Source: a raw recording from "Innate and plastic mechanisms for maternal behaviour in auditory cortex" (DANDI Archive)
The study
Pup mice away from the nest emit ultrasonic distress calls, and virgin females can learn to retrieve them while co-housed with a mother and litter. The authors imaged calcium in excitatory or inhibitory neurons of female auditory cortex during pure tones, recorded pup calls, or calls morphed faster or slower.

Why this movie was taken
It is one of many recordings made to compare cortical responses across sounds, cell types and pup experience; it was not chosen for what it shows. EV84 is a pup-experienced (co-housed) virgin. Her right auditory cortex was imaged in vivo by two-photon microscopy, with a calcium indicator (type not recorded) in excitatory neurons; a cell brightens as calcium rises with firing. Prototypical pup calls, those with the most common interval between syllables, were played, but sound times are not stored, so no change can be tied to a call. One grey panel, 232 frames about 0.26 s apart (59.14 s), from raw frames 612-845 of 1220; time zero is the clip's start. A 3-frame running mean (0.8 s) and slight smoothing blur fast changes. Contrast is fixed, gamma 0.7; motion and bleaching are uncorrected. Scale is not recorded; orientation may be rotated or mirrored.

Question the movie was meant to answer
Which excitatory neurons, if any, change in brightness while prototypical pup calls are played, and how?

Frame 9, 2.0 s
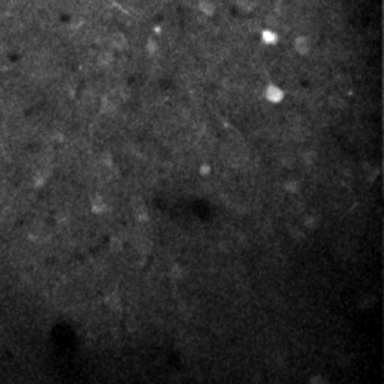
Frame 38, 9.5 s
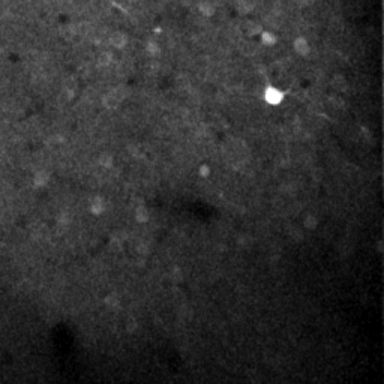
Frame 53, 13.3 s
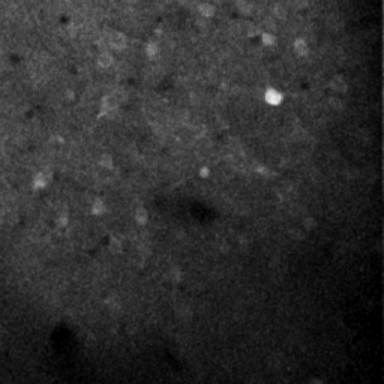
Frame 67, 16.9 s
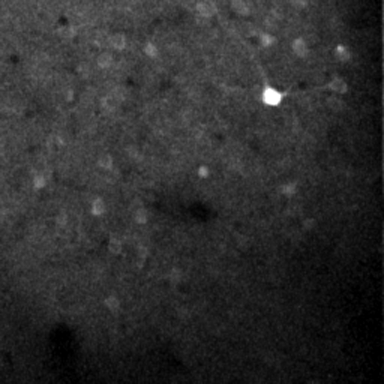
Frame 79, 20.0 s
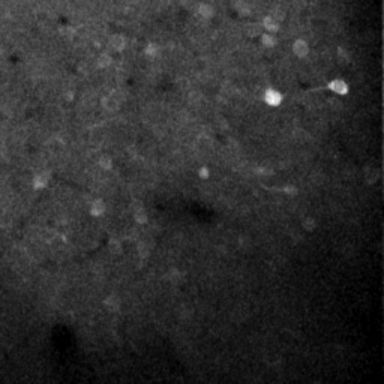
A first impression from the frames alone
The same scattered set of neurites appears in two separate epochs, about 2-10 s and 32-38 s, while the close-up neuron is bursting. The notes treat these neurites as unrelated brief events. On the contact sheets several reappear at what look like the same places. The upper dot shows at 2.0-9.5 s and again at 33.3-37 s, and the oblique neurite beside it at 6.7-8.4 and 33.3-35.3 s. The two-point neurite shows at 6.7 and 32.0 s. The curved neurite and edge patch show at 9.5 and 33.3-33.8 s, and a far-edge dot at 1.5-2.0 and 36.6-38.7 s. In the sampled frames between about 18 and 30 s this set is largely absent. Both epochs include tissue movement and a close-up neuron burst. One explanation is that the brain moved to the same slightly different depth twice, exposing the same processes. The other is a set of axons and dendrites that become active together when the animal moves or is aroused. The order differs between epochs and the two-point neurite precedes the 33 s shift, which a single depth change does not easily explain.

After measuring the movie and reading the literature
Same nerve fibres light twice, not a group
Several fine nerve fibres in a mouse's hearing cortex lit up at the same places in two separate spells, and repeating the first spell's shift in focus does not explain the second, but in another recording of the same spot they did not return as a group, and only one of the four independent signals came back alongside a nearby cell.

What cannot be tested comes first. There is no record of running, pupil or sound times and no reference stack, so the cause of these signals is open. Everything rests on one mouse and one field.

The first reader saw scattered thin processes light up at about 2-10 s and again at 32-38 s. All 7 of 7 named sites do so at the same registered pixels. They carry four time courses: top dot with oblique neurite, the two ends of the two-point neurite, curved neurite with edge patch, and the far-edge dot. Order changes between spells, and the two-point neurite fires before the close-up neuron, so 'while it is bursting' is only partly right.

Did the brain move twice to the same depth? The first spell includes a real excursion, about 4.5 px, and two of three static cells dim. The second has under about 1 px vertically. A focus pattern learned from the first spell scores 0.90 on held-out frames but 0.21 in the second, when the top dot is brighter. This argues against repetition of that shift. It does not exclude another one, and the proxy does correlate with the dot (0.65).

Is it a functional group? In the tone recording of the same field, 2 of 7 sites return with the close-up neuron; the curved neurite fires at another time. In the main movie, overlap at the reader's own windows is nominally above chance (4 units against 1.3-1.4, p about 0.03, weaker at other settings). Some window pair with as much overlap is as common in shuffled data (p=0.49-0.95). Because the windows were noticed for their coincidence, the second test is the fairer. Active sites do not increase with displacement in four movies.

One pairing is left. Dot and close-up neuron correlate at 0.60 in calls (p=0.12) and 0.83 in tones (p=0.009). Four of six close-up rises and three of four dot episodes agree. But their rises lock poorly (0.27 and 0.08), and a dim site matches the dot better in tones (0.88) while failing in calls (-0.46). I treat it as a weak lead.

Could processing have made this? The 3-frame mean blurs order by under a second and cannot place transients 20 s apart at one spot; no frames repeat. The excerpt, 234 of 1220 raw frames, does matter: two spells in 59 s may look special only because the rest was not seen. Saturation flattens the close-up trace in 56 frames.

Shared calcium along a dendrite is established (PMC6974354). The source paper could not be opened. I conclude that the recurrence is real, repeated depth unlikely, and a whole-set ensemble unsupported.

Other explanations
1) Two visits to the same depth: about 8% for the set. Missing test: a reference stack. Substitute: a focus pattern learned from epoch A on 67,237 pixels away from active cells gives 0.90-0.91 on held-out A frames (positive control), 0.21 at 33-37 s, 0.05-0.07 at tones 43-48 s, yet the top dot is brighter in C (104) than A (88), and dips when displacement peaks. The proxy stays at 0.14 after 40 s with the set dark. FOR depth: the proxy is slightly raised in C over its 0.00 baseline (sd 0.06), correlates 0.65 with the dot in calls and 0.45-0.50 in tones, and the dot correlates 0.62 with vertical shift. Two of three static somata dim in A and not in C; the third does not follow this pattern. Focus may therefore modulate signals in A, and a different axial shift is not excluded.
2) Movement or arousal ensemble of all members: about 15%. Missing test: running or pupil record. FOR: top-dot rises start near displacements at about 1 and 41 s. AGAINST: order varies, 5 of 7 sites fail to join in tones, and the count of active sites does not rise with displacement in 4 of 4 movies (r=-0.30, -0.01, 0.12, -0.10).
3) Call-locked responses: not testable without sound times; dot+oblique also fire in the tone recording.
4) Branches of the close-up neuron: unlikely for two-point, far-edge and curved sites (r=0.04-0.24); patch is 0.43 and dot/oblique about 0.6, so not excluded for those.
5) Noise, splice, display or averaging: unlikely. 103 positive vs 0 negative peaks; no identical consecutive frames; the dot box contains saturated pixels in only 3 main frames. The close-up soma saturates in 56 main frames, which flattens its trace and limits its correlations.

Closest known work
PMC6974354 (passages opened), nearest: layer 5 dendrites of one cell share near-identical calcium signals, sibling tuft branches r=0.92. Same: segments of one process light together. Differs: visual cortex, traced cells, known state. Left as new: only the loose dot-close-up pairing, unproven.
PMC7318612 (passages opened): axial motion of a few microns changes the brightness of small structures. Same worry; differs: reference volume and synaptic reporter.
PMC10499203 (passages opened): auditory-cortex excitatory cells have diverse correlations with running speed. Differs: running measured, somata.
PMC8376248 (passages opened): recurring cortical ensembles. Differs: visual-cortex somata, tracked over weeks.
PMC13326863 (passages opened): twitches are represented in auditory cortex. Differs: whiskers filmed.
PMC10238096 (not opened, search abstract): cholinergic and noradrenergic axons track arousal. Differs: labelled axons.

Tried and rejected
The first registration script failed on a library argument. A first focus proxy correlated 0.98-1.0 with the saturated upper soma, so it measured that cell; rebuilt with active cells masked. The first overlap test counted soma parts as units; rerun without them. A sequence upper soma, dot, close-up looked alike at 31 and 40 s, but the upper soma also fires at about 45.5 and 57.7 s in main without the dot: not claimed. Two-end correlations in tones (two-point 0.36, curved/patch 0.21, nominal p=0.005): the curved/patch value fits small peaks near 28 s, while the two-point sites show no interval above threshold. The detector missed the dim site at (352,152), so its ranking of partners is incomplete.

